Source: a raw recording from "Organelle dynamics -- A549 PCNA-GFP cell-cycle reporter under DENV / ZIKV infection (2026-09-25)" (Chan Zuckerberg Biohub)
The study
Live A549 human lung adenocarcinoma cells with PCNA endogenously tagged with GFP, a reporter of DNA replication foci and S phase, were left uninfected or infected with Dengue or Zika virus at MOI 5 (70,000 cells seeded per well) and imaged in 3D on the mantis correlative label-free and light-sheet microscope. There are 33 fields for each of the three conditions.

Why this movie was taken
It is one field of the Dengue condition in a systematic collection, not chosen for what it shows, and it may be uneventful. Left: PCNA-GFP fluorescence (white). Right: label-free phase of the same field, one plane. 91 frames, 30 min apart, from 3 h to 48 h after infection; 0.227 µm per pixel. Virus was added before filming, and no channel reports which cells are infected. Fluorescence is a projection that may not span the cells' whole depth, reduced in size, with fixed contrast and gamma 0.55; the brightest parts can saturate. Bleaching, drift and focus are uncorrected. Fields of one well can overlap, so they are not independent replicates. Uninfected (C2) and Zika (C4) movies share the layout.

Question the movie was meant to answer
How do the PCNA-GFP signal, cell-cycle behaviour and cell appearance change, if at all, between 3 h and 48 h after exposure to Dengue virus?

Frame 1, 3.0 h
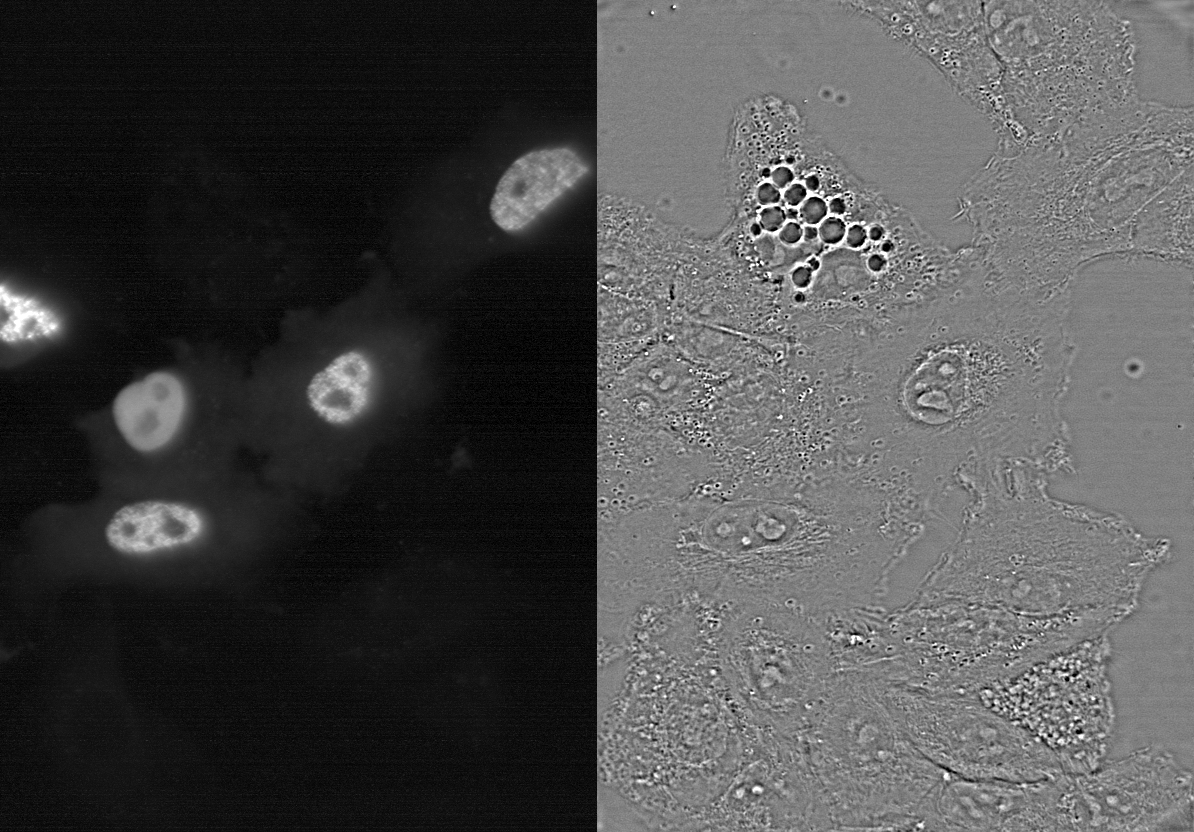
These A549 cells are an adherent lung carcinoma line, spread as a loose sheet with open gaps. PCNA is the sliding clamp that holds DNA polymerase on its template. In G1 and G2 it is spread evenly through the nucleoplasm, and in S phase it gathers at replication sites, from many fine foci early to fewer, larger ones late. Dengue enters by endocytosis and copies its RNA on remodelled ER membranes, so it does not need host DNA synthesis. The experiment asks whether infection nonetheless alters cycling, shape or survival.

At 3 h, only five nuclei carry clear PCNA-GFP, although phase shows many more cells. The dark ones probably lack the tag or express little, so their cycle phase cannot be read. Four labelled nuclei have a granular or clumped signal around dark nucleoli, consistent with active S phase; the one at the left edge is brightest and coarsest. The fifth is smooth apart from its nucleoli, so it is in G1 or G2. No cell is visibly in mitosis.

Most cells are flat and attached. One is filled with large round vacuoles or lipid droplets, and another is packed with granules. This early, such features probably predate any viral effect, and nothing here identifies an infected cell.

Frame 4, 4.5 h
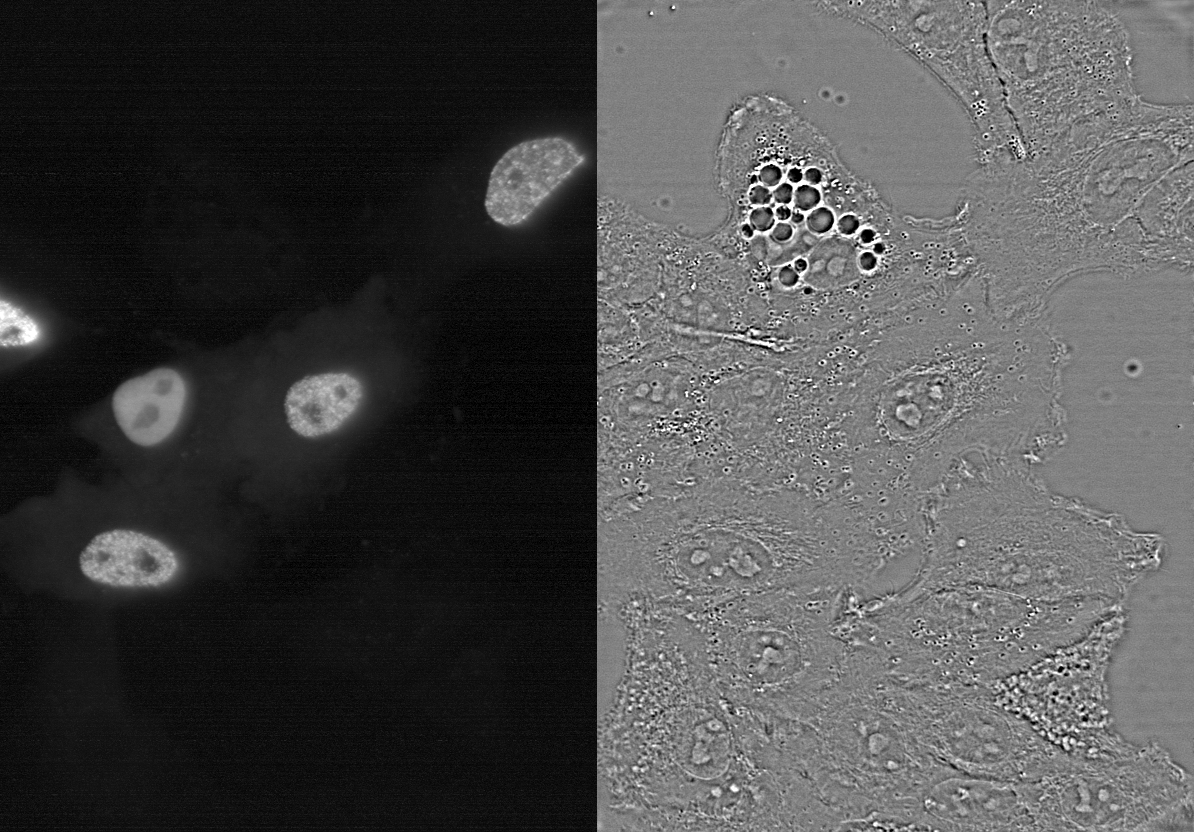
Replication is advancing in the labelled cells, with no sign yet of a stall. In the two central S-phase nuclei, PCNA shifts gradually from a coarse, mesh-like pattern to finer, more separate grains, while the dark nucleoli stay clear. The upper-right nucleus now shows more discrete foci, some along its rim. Mid-S cells typically place PCNA there as replication moves into heterochromatin at the nuclear periphery, so this nucleus is probably furthest along, although a change of focus could add to the sharpening. The smooth nucleus stays smooth, so it has not entered S phase if it is in G1, and G2 remains possible.

The cells are also crawling: the two central S-phase nuclei shift position and one rotates, the gap between neighbouring cells narrows, and the vacuole-filled cell spreads a broad, rounded edge into free space. Its large vesicles shift but persist. No cell in the sheet visibly divides or dies, and nothing points to a Dengue effect.

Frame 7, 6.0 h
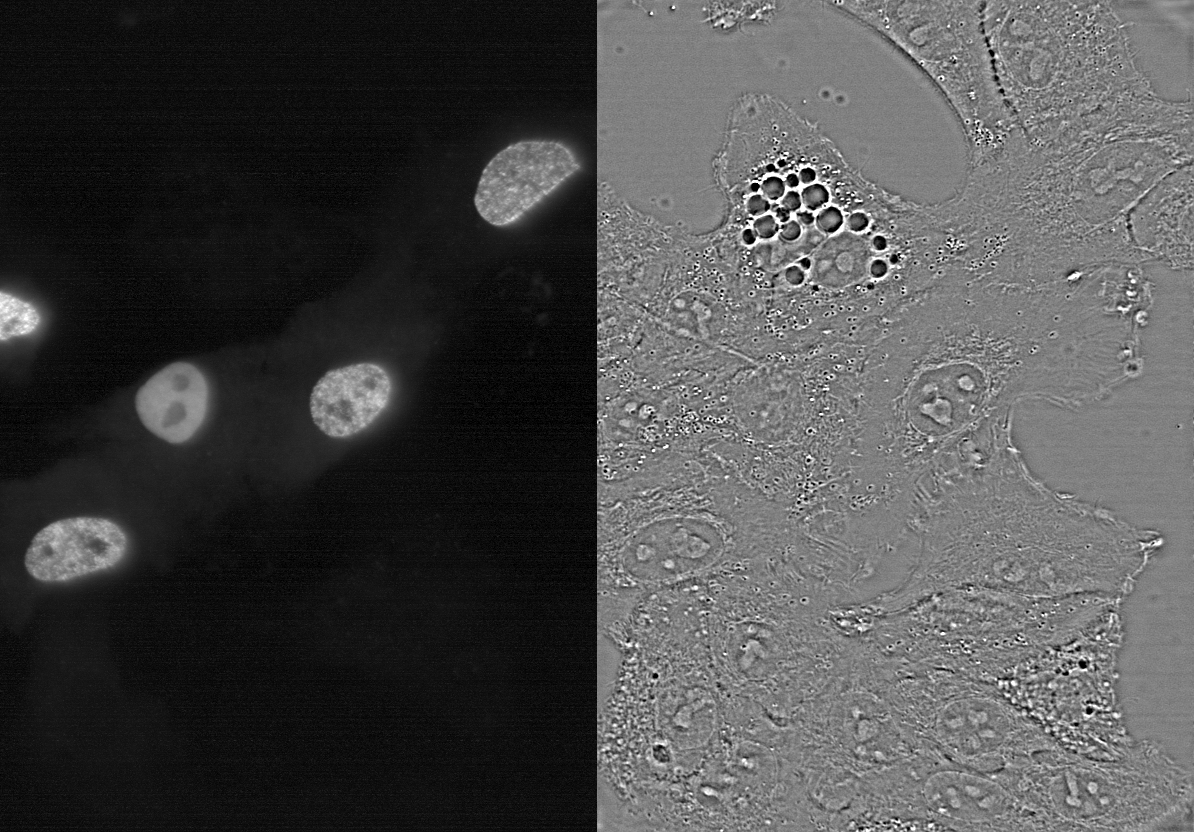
The four labelled S-phase cells are still replicating DNA at 6 h: PCNA-GFP stays granular and excluded from nucleoli in each, so none has visibly left S phase. Since 3 h the two central S-phase nuclei have broadened by 20 to 30% and the upper-right one by nearly a fifth, as expected when DNA content rises. The smooth nucleus keeps its size, which argues against general flattening of the sheet as the cause. The upper-right nucleus keeps a bright rim, but its interior foci look finer, not larger. The earlier coarse-to-fine shift was therefore weak evidence of progress, since S phase usually runs from fine to coarse foci, and that nucleus's lead is uncertain. The smooth nucleus remains outside S phase.

Motility is the other clear change. Beside the central right S-phase nucleus, a thin lamella pushes into the open gap and ends in a ruffled edge, probably driven by branched actin. The lower-left S-phase nucleus travels away from that neighbour. The vacuole-filled cell keeps its vesicles, while its protrusion becomes thinner and more angular. No division, death or clear Dengue effect is visible.

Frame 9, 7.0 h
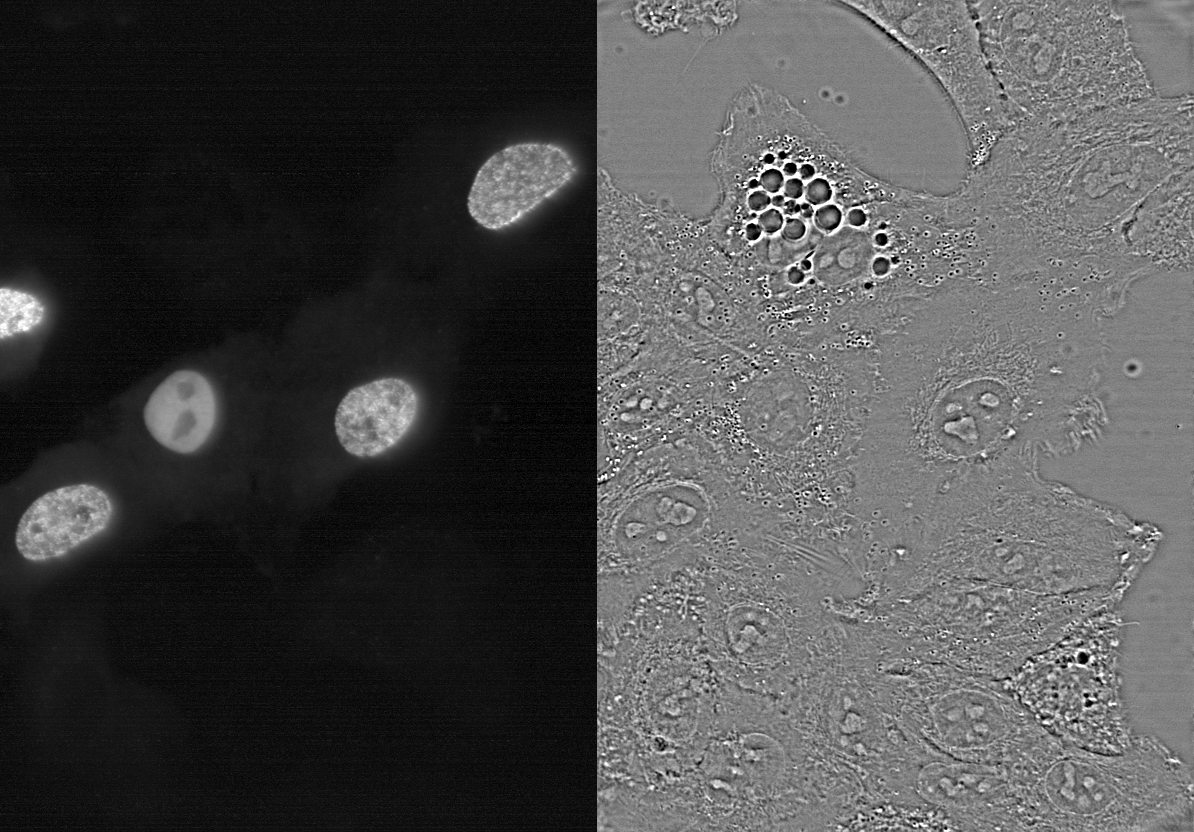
The right central S-phase cell is partly withdrawing its leading edge, even as its nucleus moves toward the open space. The broad lamella beside it pulls back and leaves a wavy, folded margin, probably where weakly anchored membrane lifts and is drawn rearward by actomyosin. Such protrusion-retraction cycles are normal in crawling epithelial cells. Below this cell, the small gap to its neighbour closes as thin, streaked cytoplasm spreads over it, so one edge retreats while another advances.

DNA replication continues. The two central S-phase nuclei look more reticulated, with PCNA gathered into small patches and, in the lower-left one, more clearly along the rim. The upper-right nucleus shows bright foci along its lower border. This fits movement toward mid S, but the change is modest and nuclear rotation or focus could contribute. The smooth nucleus remains outside S phase. The vacuole-filled cell keeps its vesicles, no cell visibly divides or dies, and no change can be assigned to Dengue.

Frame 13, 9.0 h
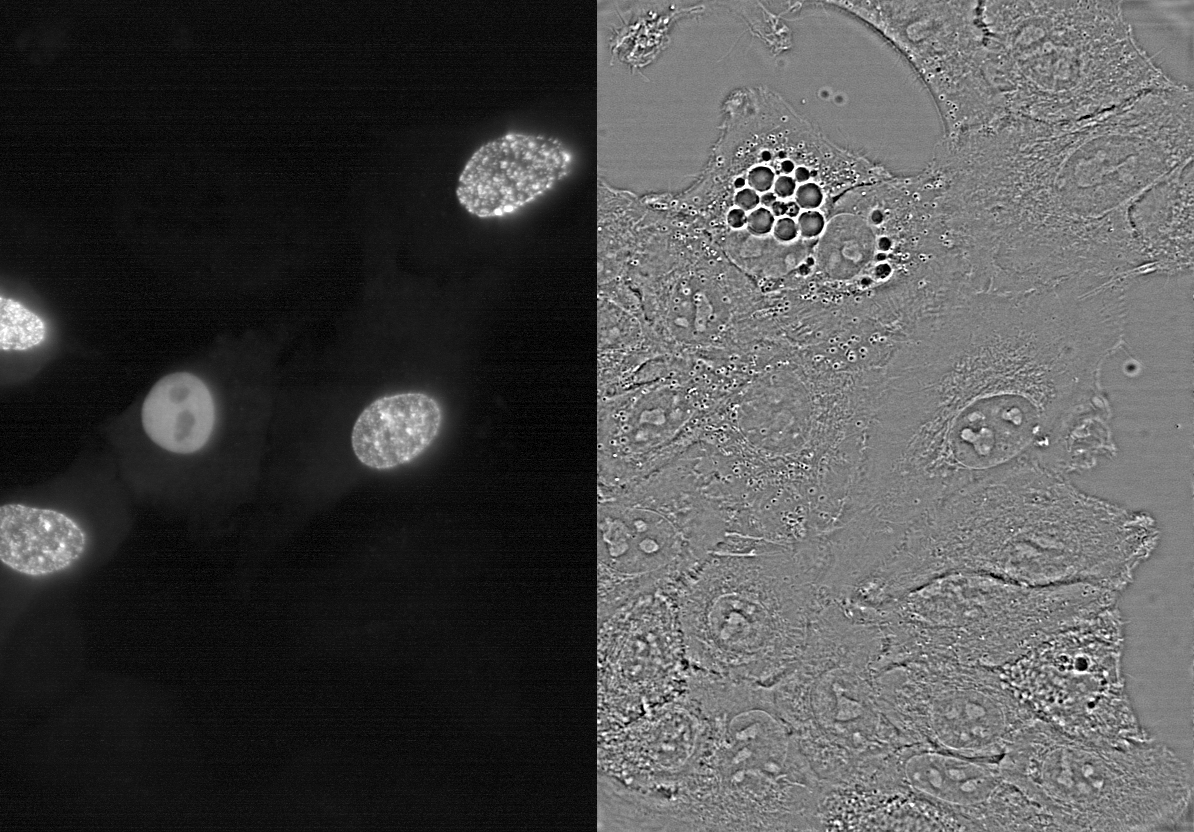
One cell in the lower-left part of the sheet, with almost no PCNA-GFP, completes the first division seen here. It is flat at 7.5 h, rounded and held by retraction fibres at 8.0 h, and replaced by two adjoining granular cells at 8.5 h, which are flattening by 9.0 h. A bar across the rounded cell is probably the metaphase plate. Its faint, even GFP glow fits PCNA released after nuclear envelope breakdown, suggesting that this dim cell expresses little tag rather than none. Mitosis can therefore still finish after Dengue exposure, though this cell's infection status is unknown.

Replication is now advancing more convincingly. PCNA gathers into fewer, brighter foci in both central S-phase nuclei and, most clearly, into separate spots inside and along the rim of the upper-right nucleus. The trend builds over several frames and persists as the lower-left nucleus rotates, consistent with mid-to-late S phase and heterochromatin replication. The smooth nucleus remains outside S phase.

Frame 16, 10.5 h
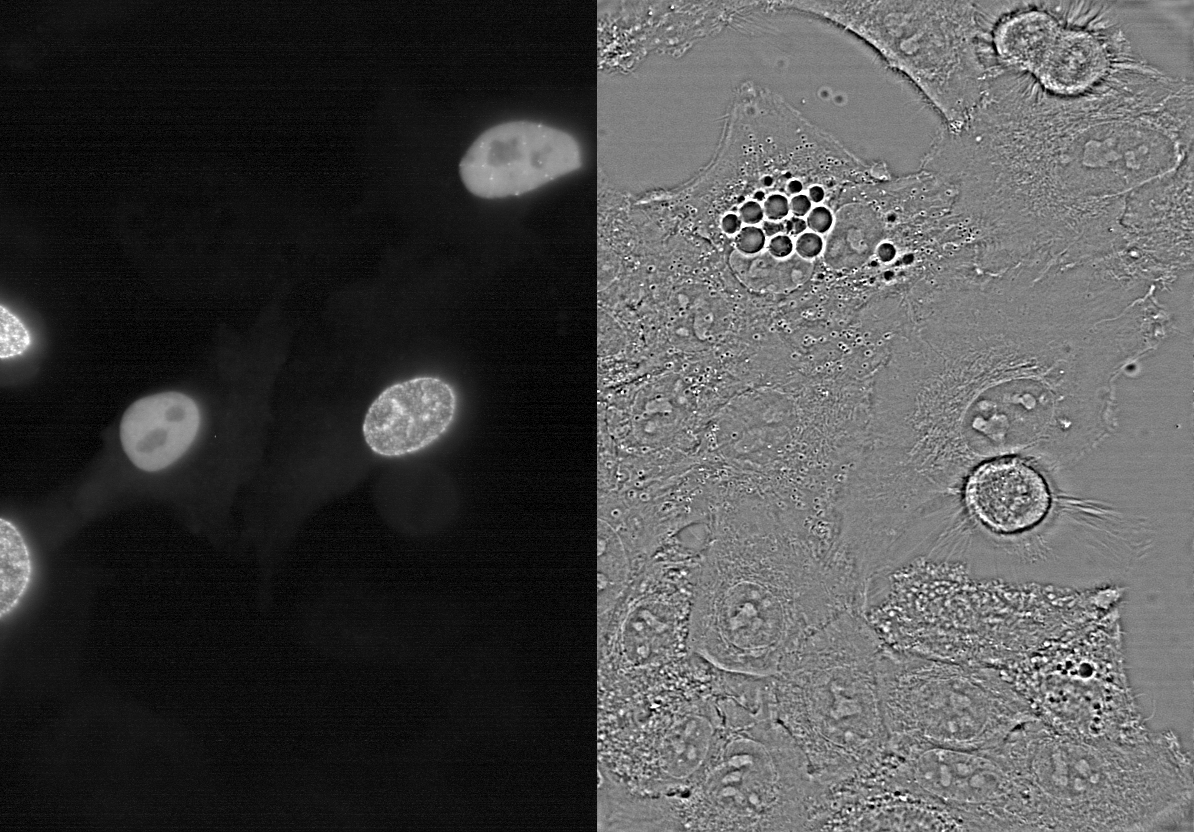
The upper-right cell finishes replicating its DNA and enters G2. Its PCNA condenses into fewer, larger, brighter foci through 10.0 h, the late-S pattern of heterochromatin replication. By 10.5 h nearly all have dispersed into an even nucleoplasmic signal with dark nucleoli and only a few residual specks. Clamps are probably unloaded as the last forks finish, and the quick switch after gradual coarsening argues against a focus artefact. This settles the doubt raised at 6 h: this nucleus did lead. The right central nucleus is still in S phase, with PCNA now lining its rim and internal patches.

Division also picks up among dim cells. One near the right-hand gap becomes two rounded daughters at 10.0 h, each faintly GFP-positive, and these flatten into granular cytoplasm by 10.5 h. Its neighbour then rounds up on retraction fibres, and another pair appears at the upper right. S-phase completion and mitosis thus continue after Dengue exposure, though infection in these cells is unknown.

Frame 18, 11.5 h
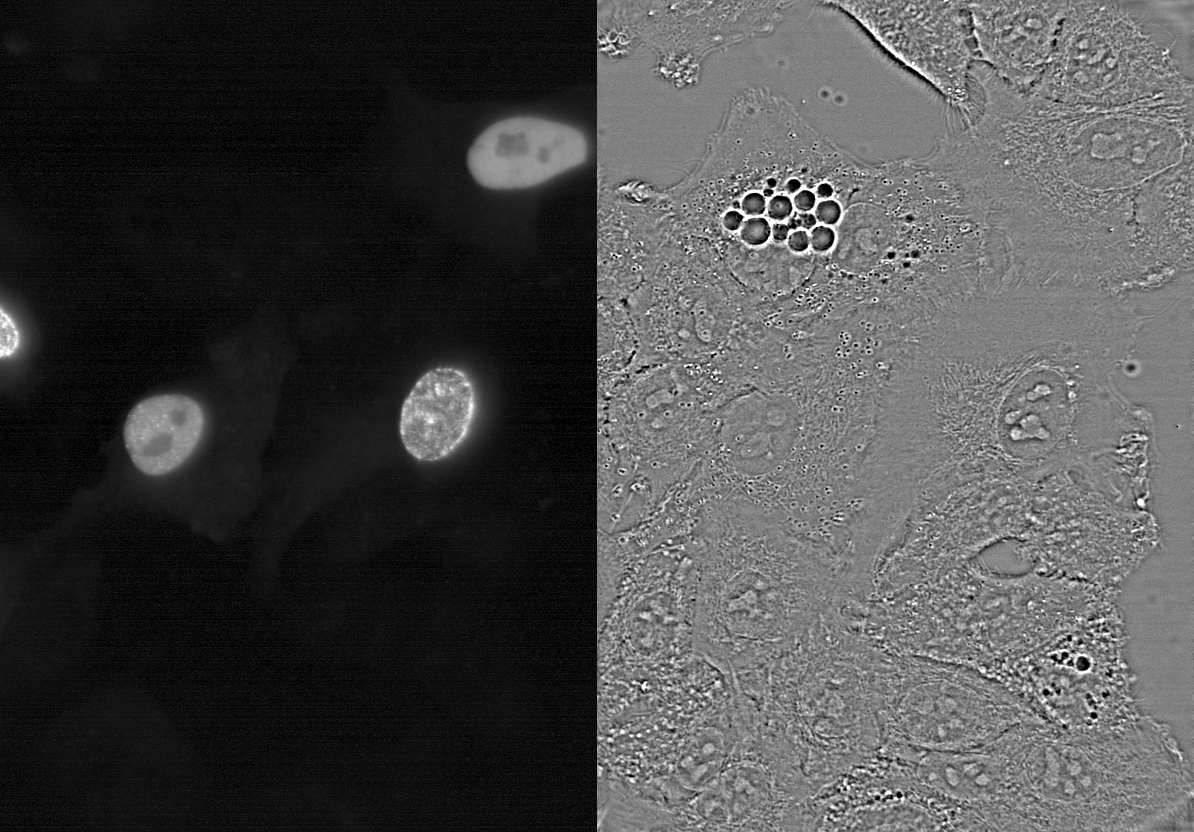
The smooth nucleus left of centre may be starting S phase, which would make it a G1 cell all along and largely rule out G2. Its PCNA is still even at 11.0 h and turns faintly grainy only at 11.5 h, while the nucleoli stay dark. This fits the first clamps loading at early-firing origins. PCNA recruited to DNA repair could look similar, so persistence and strengthening of the grain will be the test.

The upper-right nucleus loses its last specks, supporting its entry into G2. The right central nucleus is still replicating, with stronger patches at its rim and interior, consistent with mid-to-late S phase. The lower-left S-phase cell crawls out of view by 11.5 h with its foci still present, so the end of its S phase is not seen.

The rounded cell below the right central nucleus divides by 11.0 h, and its daughters flatten by 11.5 h, spreading against the cells below and leaving a small lens-shaped gap. The upper-right pair has also respread, with nucleoli visible again. S-phase entry after Dengue exposure therefore appears possible, though this cell's infection status is unknown.

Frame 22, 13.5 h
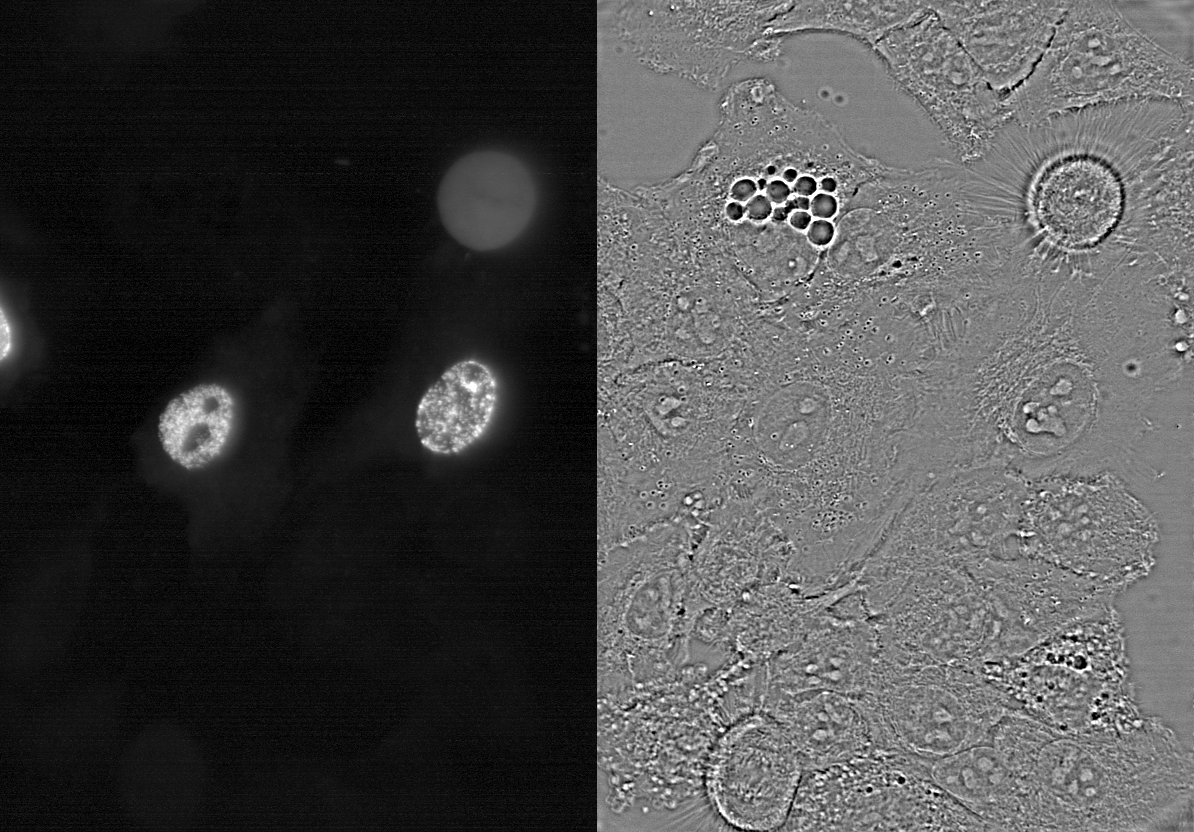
The upper-right cell has gone from G2 into mitosis, about 3 h after its late-S foci dispersed, so this cell shows no G2 arrest. At 13.0 h its nucleus is still intact, with the nucleoli losing definition. By 13.5 h the cell is round, held by radiating retraction fibres, and PCNA-GFP fills it evenly. The envelope has broken down, so the same pool probably looks dimmer because it is diluted through the whole cell. A faint dark bar across the middle is probably the metaphase plate, excluding PCNA.

The left central nucleus passes the test set at 11.5 h: its foci become bright and dense by 12.0 h and persist, supporting S-phase entry over a brief repair response. The right central nucleus is still replicating, with brighter, more separate foci, probably approaching late S.

Among the dim cells below, one rounds at 12.0 h and becomes a pair by 12.5 h. Another rounds at 13.0 h and a further one at 13.5 h. Cycling therefore continues, with no identifiable Dengue effect.

